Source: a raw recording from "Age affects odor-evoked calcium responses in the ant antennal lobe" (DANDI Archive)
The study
The authors use volumetric two-photon calcium imaging of the antennal lobe in living clonal raider ants (Ooceraea biroi) to ask whether odour coding differs between young, nurse-like workers (about two weeks old) and older, forager-like workers (about two months old). Ants receive five general odorants, two alarm pheromones or paraffin oil solvent; the odours are at 3% or 48%.

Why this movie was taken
It is one of many recordings across ages, odours and concentrations, not chosen for what it shows. A 61-day-old worker (ant1, 11 January 2023) receives 3% ethanol, triggered from 2.4 to 7.4 s. GCaMP6s in Orco-positive olfactory sensory neurons reports calcium in their axons in the glomeruli. Right antennal lobe; up is lateral, right is anterior. Top row: mean of 4 planes, 25-70 µm deep; bottom row: mean of 4 planes, 85-130 µm. Left: fluorescence; right: dF/F against the first 3 volumes (dark grey no change, brighter a rise, black a fall). 40 volumes, 1.21 s apart, 0-47.18 s; pixels 0.385 µm. Only 8 of 33 planes are used, so some glomeruli are missed. Planes are aligned in x and y only; depth shifts can cause flicker or mottling, and bleaching is uncorrected.

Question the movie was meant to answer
Does calcium in the glomeruli change around the ethanol stimulus in this older ant, and if so where and when?

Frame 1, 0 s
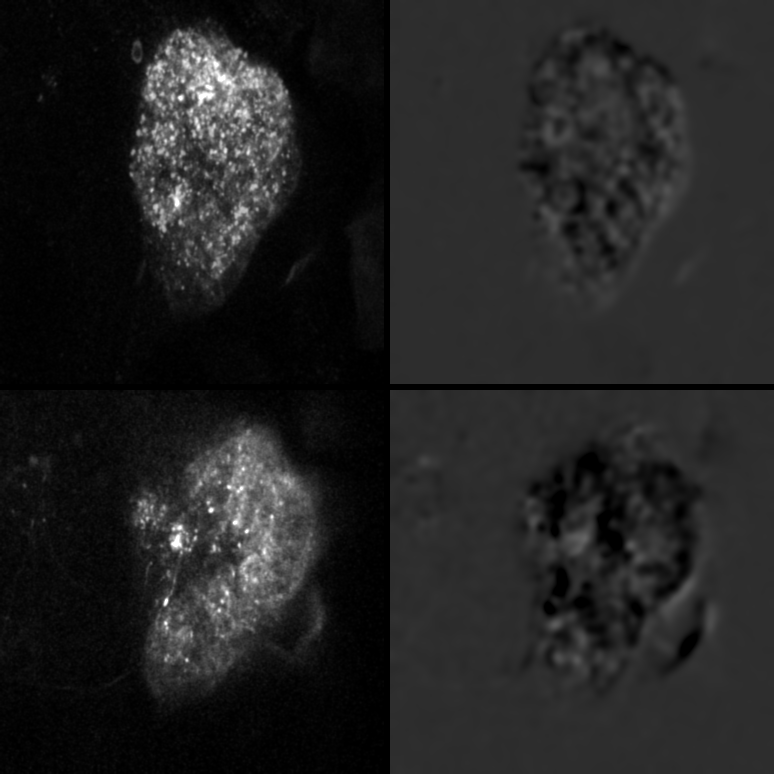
The antennal lobe is the ant's first olfactory relay: sensory neurons in the antenna send axons here, and those sharing a receptor generally converge on one glomerulus, where they synapse onto projection neurons and local interneurons. Clonal raider ants have roughly 500 glomeruli, known from other work. Most odorant receptors work with Orco as an odour-gated cation channel, so an odour depolarises a subset of neurons, spikes reach the axon terminals, and calcium enters. GCaMP6s in the Orco-positive neurons reports that presynaptic input, not the output of the lobe. Ethanol at 3% will test which glomeruli, if any, this old worker's neurons activate.

At 0 s the lobe is unstimulated. Resting GCaMP6s already outlines the axon terminals: they fill the superficial planes with dense puncta, and deeper they form smoother neuropil around a dimmer core, with bright puncta and a thin, probably axonal, fibre on the posterior side. The dF/F map shows no glomerulus-shaped rise. Its mottled falls, especially in the deep planes, are probably not inhibition: this volume belongs to its own baseline, and the paired light and dark edges beside the anteromedial structure suggest the brain shifted slightly. Only a later rise that stays within one glomerulus would be convincing.

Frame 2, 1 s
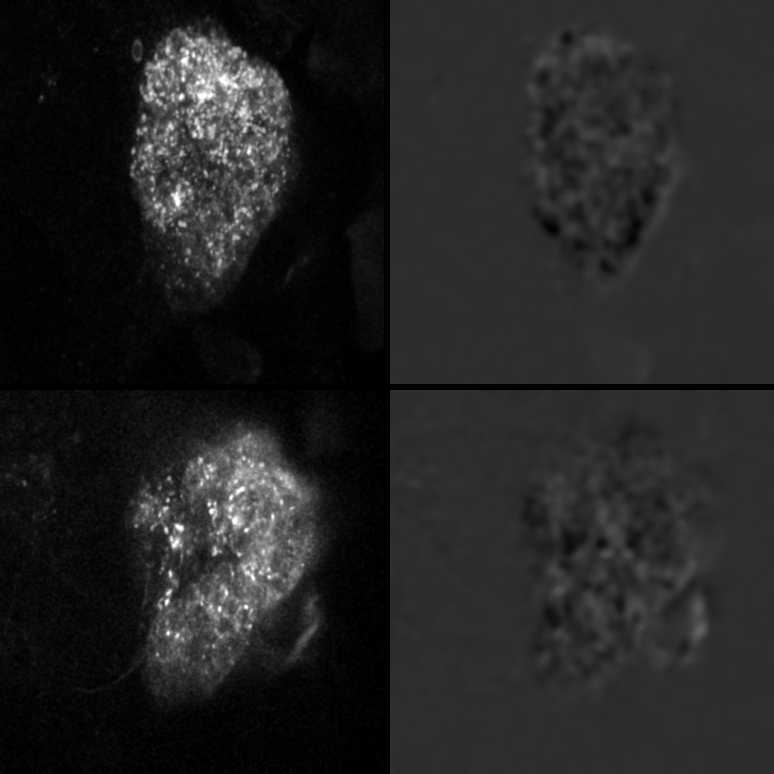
The antennal lobe is still unstimulated, about a second before the ethanol trigger, and its sensory axons show no odour-like calcium rise. What changed is probably which tissue lies in the imaged planes. In the deep lobe, different puncta come into view, a rounded, probably glomerular outline studded with bright terminals appears in the anterolateral part, and the structure beside the anteromedial edge changes from a curved loop to a short rod. Calcium entry could brighten terminals but would not redraw their anatomy together with a structure outside the neuropil, so a small depth movement of the brain, perhaps from muscle or haemolymph pumping, fits better.

The deep dF/F falls have mostly faded to weak mottling, which supports the earlier reading that they were not inhibition. The superficial terminals keep nearly the same pattern, with only scattered small dF/F changes. This volume is also part of the baseline, so movement is built into the reference, especially for the deep glomeruli.

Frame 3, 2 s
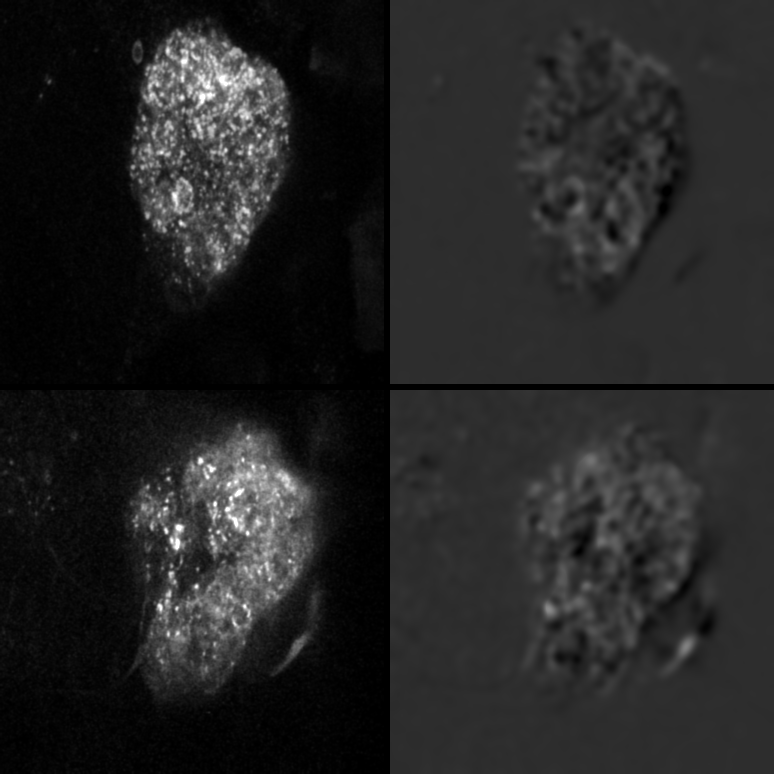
The antennal lobe has reached the ethanol trigger, but its sensory axons show no clear odour response yet. This volume begins at about 2.4 s, and the vapour must still reach the antenna, bind receptors and drive spikes to the terminals, so little calcium entry is expected, though the last planes scanned could catch an early onset.

The tissue is probably still moving in depth. In the superficial posteromedial lobe, terminals that looked like a bright cluster now form a small ring, perhaps a glomerulus cut at another level. Deeper, the rounded anterolateral outline is less distinct, another small ring appears anteromedially, and the posterior fibre lies closer to the lobe. The rod outside the neuropil has also shifted medially, leaving adjacent dF/F rise and fall.

The faint, patchy dF/F rise across the deep neuropil fits this movement better than selective input. This is the last baseline volume, so any very early response would be partly subtracted.

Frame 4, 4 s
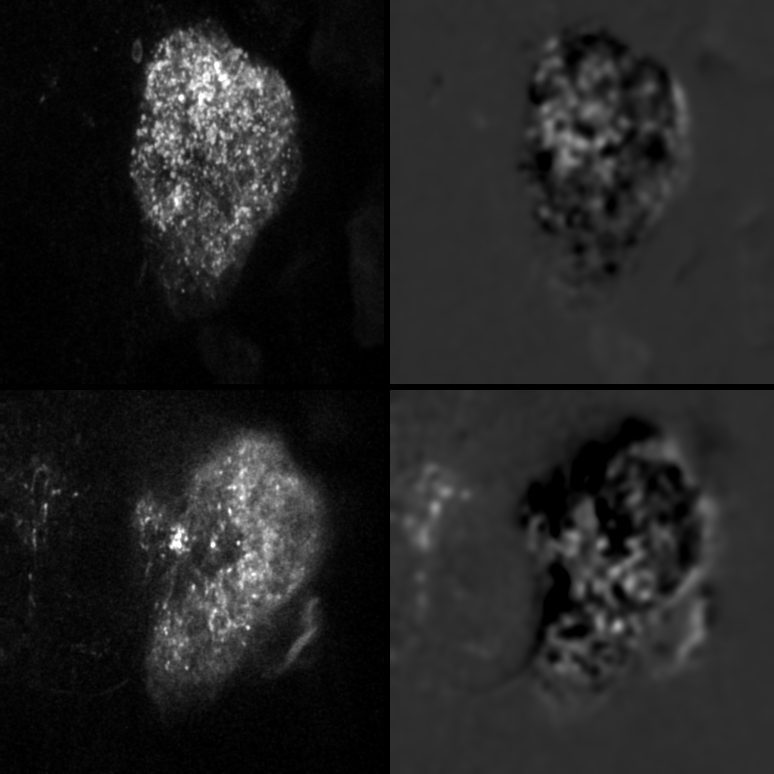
The antennal lobe is now about a second into the ethanol trigger, and two things happen together: the tissue moves strongly, and labelled processes well posterior to the lobe light up. The deep neuropil loses signal along its posterolateral and posterior margins and gains a thin rim anteriorly, many terminals disappear and the dark core changes shape, as expected if the lobe was cut at a different depth. Any weak glomerular input would be hidden beneath this.

The posterior processes are a branched, beaded arbor on a thin stem, probably neurites, faintly visible at rest and now roughly twice as bright. Displacement could bring more of them into the planes. However, in another 3% ethanol recording from this ant the same arbor brightens in the same volume while the lobe stays nearly still, so calcium entry after the odour is probably a large part of it.

The superficial terminals also rearrange. Their dF/F rise, strongest in the posterior half, is broken into puncta among equally strong falls and partly repeats the pattern seen before the odour at 0 s, so it fits displacement better than the filling of one glomerulus. Ethanol may have provoked the ant to move, but earlier shifts began before the trigger.

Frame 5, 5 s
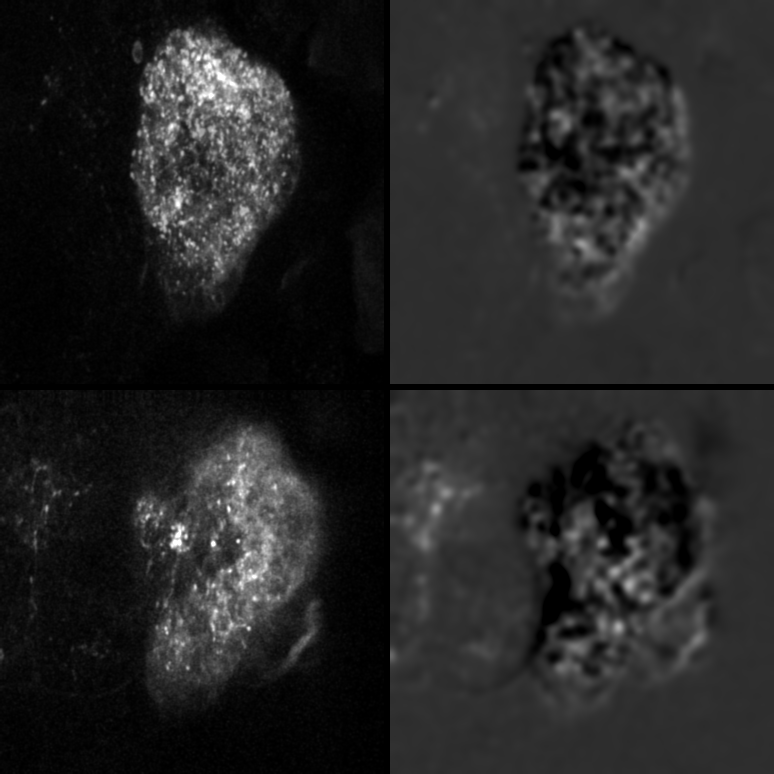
About 2.4 s into the ethanol trigger, the posterior processes stay bright in the deep planes and a matching branched arbor now brightens in the superficial planes as well, while the lobe's glomeruli show no clear response. A rise at both depths fits calcium entering an arbor that spans them better than tissue passing from one level to the other. The deep lobe keeps much the same terminal pattern and dark core as before, so the displacement has largely held.

The superficial lobe is still shifting. Most of its posterior rise has gone, with many spots now below baseline although the odour is still on. Sensory input would be expected to outlast one volume and not to undershoot so sharply, so that rise was probably mostly motion. A new rise follows the medial and anteromedial edge and spreads over the dim medial tip, as expected when tissue moves into the planes.

One small compact patch remains brighter in the posterior half, by about 20%. It could be local axonal input, but it sits among strong falls and would need to persist and repeat to count.

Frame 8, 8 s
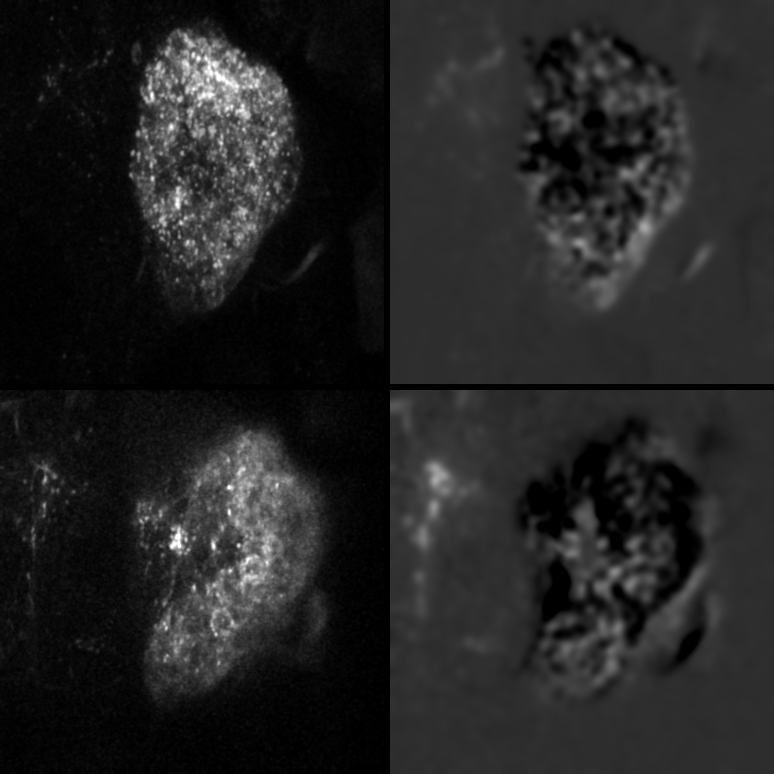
The ethanol trigger ended about a second ago, and the clearest odour-timed change is outside the lobe: the posterior arbor has stayed bright since 4 s and is near its peak at both depths. The lobe itself has kept moving, probably toward the surface. The rod beside the anteromedial lobe fades from the deep planes while a similar rod becomes clear in the superficial ones, which calcium could not do. The arbor behaves differently. It gains superficially without losing signal at depth, so it is probably reporting calcium rather than just being carried along.

No rise fills one glomerulus, even though GCaMP6s should have had time to report strong input. The deep planes probably sample a lower level of the lobe, which could explain the stronger falls along its anterior edge and the small medial ring of terminals, in view since 4 s. A mottled, rounded rise persists in the deep medial lobe, so a weak response there cannot be excluded, but its dark gaps and the changing anatomy favour motion. The compact superficial posterior patch has dimmed to about 10% above baseline yet still stands above its surroundings, so it remains a weak candidate for local input.

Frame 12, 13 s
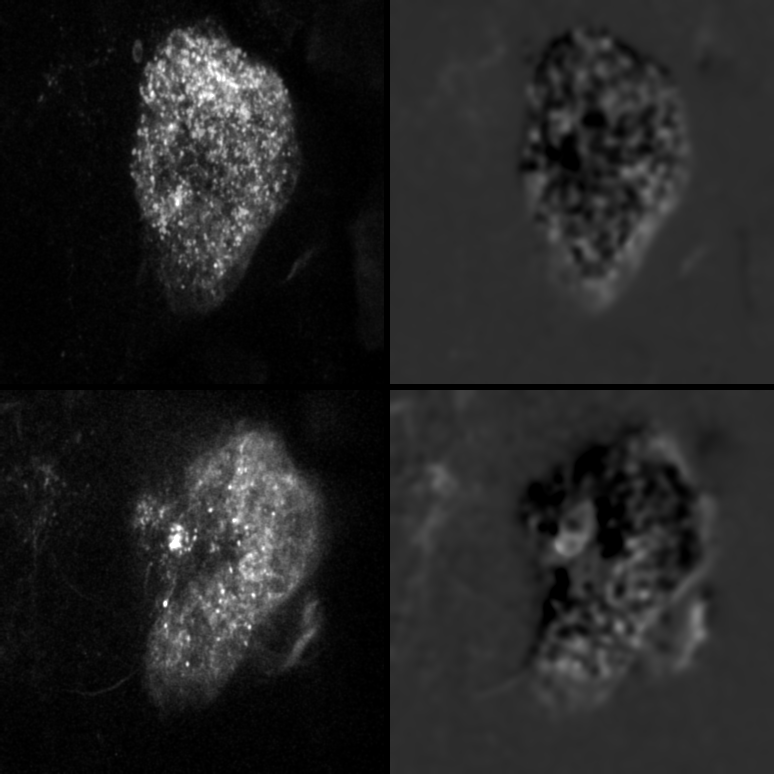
About 5 s after the ethanol trigger ended, the posterior arbor is losing its signal at both depths, roughly half of the rise having gone by 12 s. The decline is smooth and runs through volumes in which the anteromedial rod still switches, so it looks like calcium being cleared after the odour rather than tissue leaving the planes.

The lobe is probably moving partway back to its earlier depth, with no clear delayed glomerular response. The rod dims in the superficial planes and becomes sharp again in the deep ones. The return is uneven: a small ring of deep medial terminals persists at 12 s and is gone at 13 s, when the rod reappears. The dF/F falls weaken in the anterior and superficial lobe as the anatomy returns, so they were probably mostly displacement, not axons being silenced. Some remain, so the recovery is incomplete.

The best candidate for local input within the lobe is a compact rise over the bright terminals at the posterior edge of the deep core, which strengthens after odour offset. Sustained calcium there is possible, but its hollow, changing outline beside strong falls fits shifted terminals better.

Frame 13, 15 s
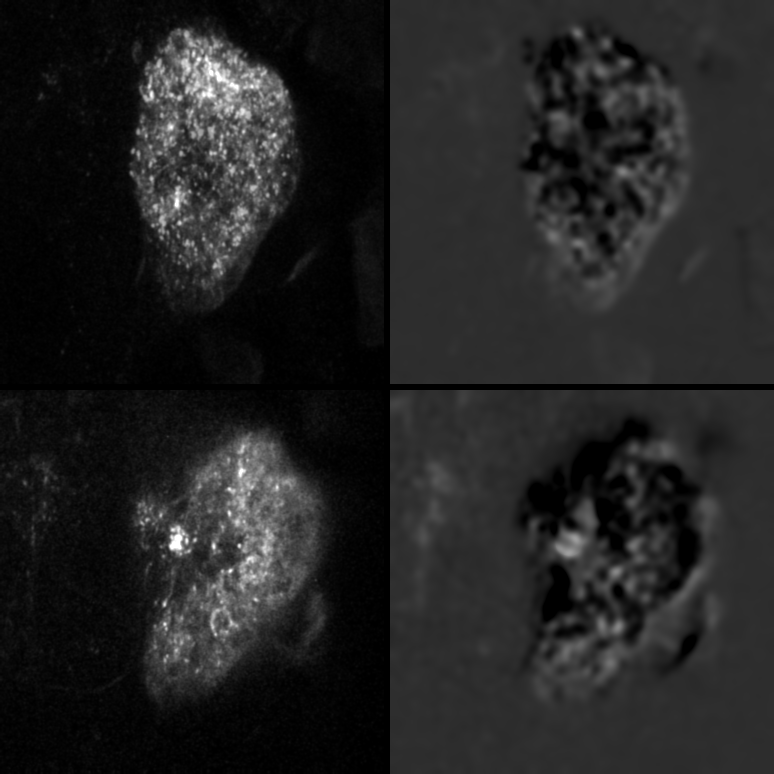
About 7 s after the ethanol trigger ended, the partial return toward the lobe's earlier depth has not held: the tissue is probably being displaced again, and the sensory axons show no clear late response. Deep down, the sharp rod beside the anteromedial lobe becomes a dim curved loop, while a small ring of terminals reappears in the medial lobe. Their opposite changes again suggest a different level of tissue in the deep planes, so the recovery described at 13 s was brief.

The dF/F falls deepen along the posterior margin and anterior edge of the deep lobe and in the superficial lobe, and a new fall marks where the rod was. This coupling to anatomy argues against widespread silencing of the axons.

The rise over the bright posterior terminals persists but is now a striped patch beside a fainter wedge. Its persistence leaves sustained calcium possible, although the reshaped outline still favours shifted terminals.

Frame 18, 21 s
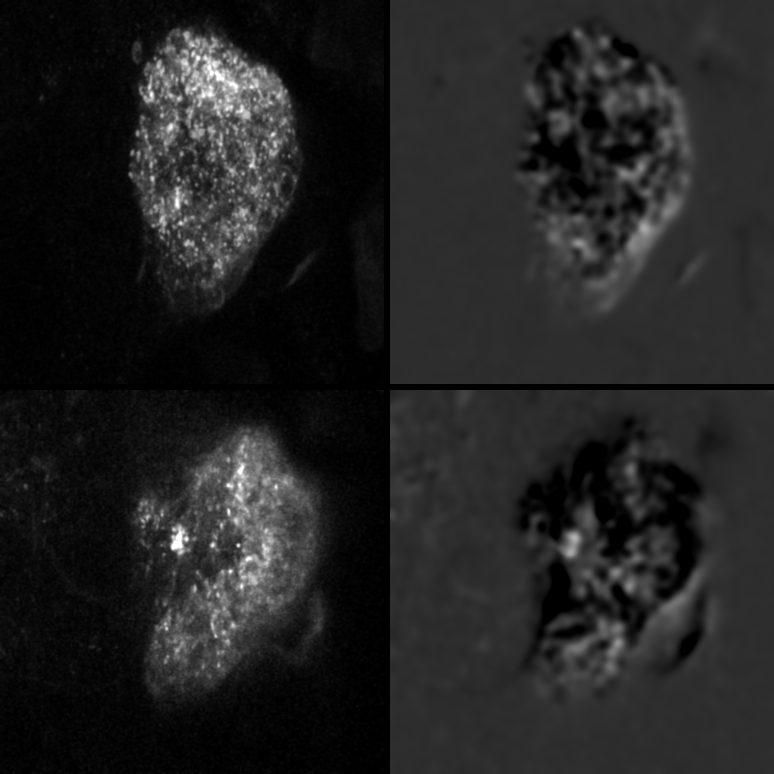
About 8 to 13 s after the ethanol trigger ended, the posterior arbor finishes its slow decline and is back near its resting brightness, while the lobe's sensory axons still show no clear glomerular response. The arbor's signal ignores the tissue's rapid movements, and the lobe remains displaced as it fades, which strengthens the case that its rise and fall were mostly calcium.

The lobe seems to be moving back and forth around its displaced position. The curved loop beside the deep anteromedial lobe becomes a rod at 17 s, largely reverts at 18 s, returns as a rod at 19 s and is a loop again at 21 s, with its dF/F switching between fall and rise. The ring of medial terminals tends to do the reverse, clearer with the loop and weaker with the rod, as expected if the two lie at different depths. Pumping of haemolymph or muscle contractions could do this, but volumes 1.21 s apart cannot give the true rhythm.

The rise over the bright posterior terminals of the core persists while narrowing to a compact spot. Sustained local calcium remains possible, but its onset was not clearly tied to ethanol.

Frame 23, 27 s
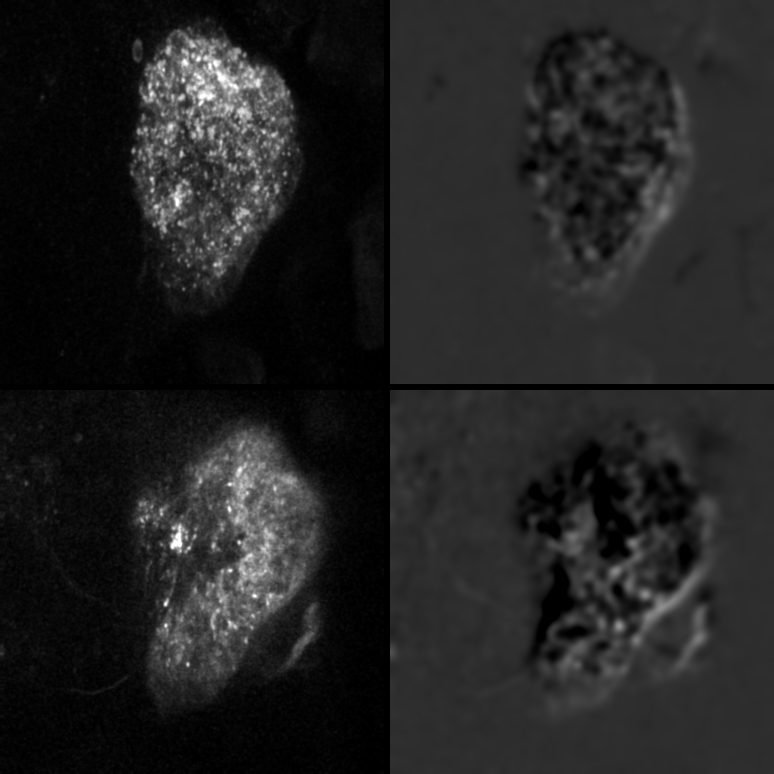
About 14 to 19 s after the ethanol trigger ended, the lobe is probably settling partway back toward its earlier depth, and the sensory axons show no new glomerular response. The structure beside the anteromedial lobe is a deep rod at 22 s, a loop at 23 s, then a rod through 27 s. Its superficial counterpart does the reverse, clear at 21 and 23 s but weak or absent in the other volumes, which strengthens the case for movement in depth. The back-and-forth may have slowed, or sampling every 1.21 s may now miss it.

The superficial dF/F falls are still deep at 25 s, after the rod has left those planes, and ease only at 27 s as the terminals regain more of their resting pattern. The return of the anatomy suggests displacement rather than silenced axons, but the lobe and the rod do not move strictly together. Deep falls persist, especially along the posterior margin, so the return is incomplete.

The compact rise over the bright posterior terminals fades gradually to a weak patch. It does not follow the rod's rapid switching, so slow calcium decay remains possible, but slow tissue drift would fit equally well, and its late peak argues against a simple ethanol response.

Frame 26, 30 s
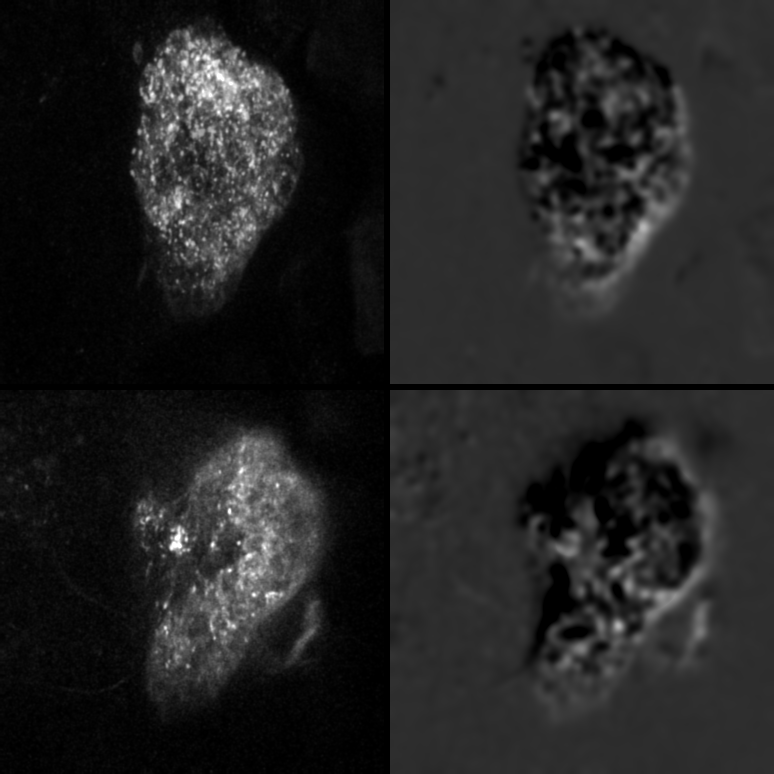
The settling has not held: about 19 to 23 s after ethanol ended, the lobe is probably shifting and deforming again, and no sensory axon population shows a convincing late response. The deep anteromedial rod weakens at 28 s, with a dF/F fall beside it and a faint counterpart in the superficial planes, then returns by 30 s. The falls at the deep lateral tip spread at 28 s, shrink at 29 s and spread again at 30 s.

Superficial falls deepen, mostly in the posterior half, while the anteromedial rim brightens. This opposite change suggests displacement rather than silenced axons. The falls persist at 30 s without the superficial rod, so the rod is not a complete guide to movement across the lobe.

The compact rise over the bright posterior terminals strengthens again at 28 s and remains, which corrects my suggestion of a gradual calcium decay. Renewed local input is possible, but its return during a shift, with a small ring appearing beside it, favours motion.

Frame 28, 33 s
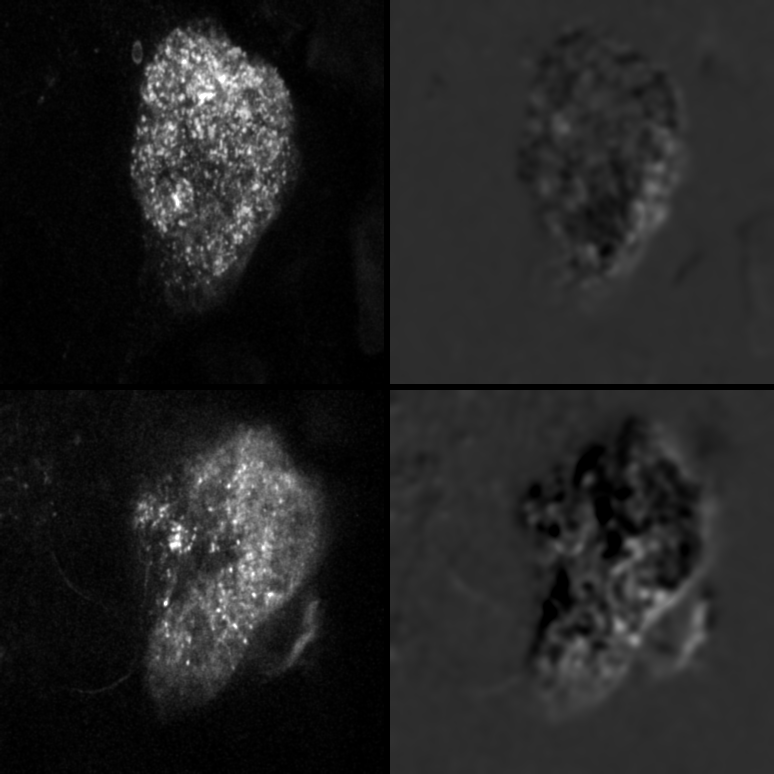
The superficial lobe has probably returned close to its baseline depth about 25 s after ethanol ended, so its axon terminals can be compared with rest more fairly than at any time since the trigger. Between 31 and 33 s most of the strong superficial dF/F falls vanish together, while the posteromedial ring of terminals seen at 2 s reappears and a small oval profile outside the posterolateral edge sharpens. Silenced axons could regain calcium, but that would not restore anatomy, and lasting bleaching would not reverse. The near-flat map suggests little lasting change in most superficial terminals; an anteromedial rise beside a medial fall probably marks residual offset. The compact posterior patch first noticed at 5 s is still about 14% above baseline. It therefore does not depend on the large displacement alone, but its lack of decay so long after the odour is unlike a simple ethanol response. A brief response hidden by motion during the odour cannot be excluded.

The deep lobe recovers less: falls shrink posterolaterally but persist around the core and posterior margin, supporting uneven deformation. The compact rise over the bright posterior terminals weakens and breaks up as the tissue shifts, further favouring motion over sustained input there.

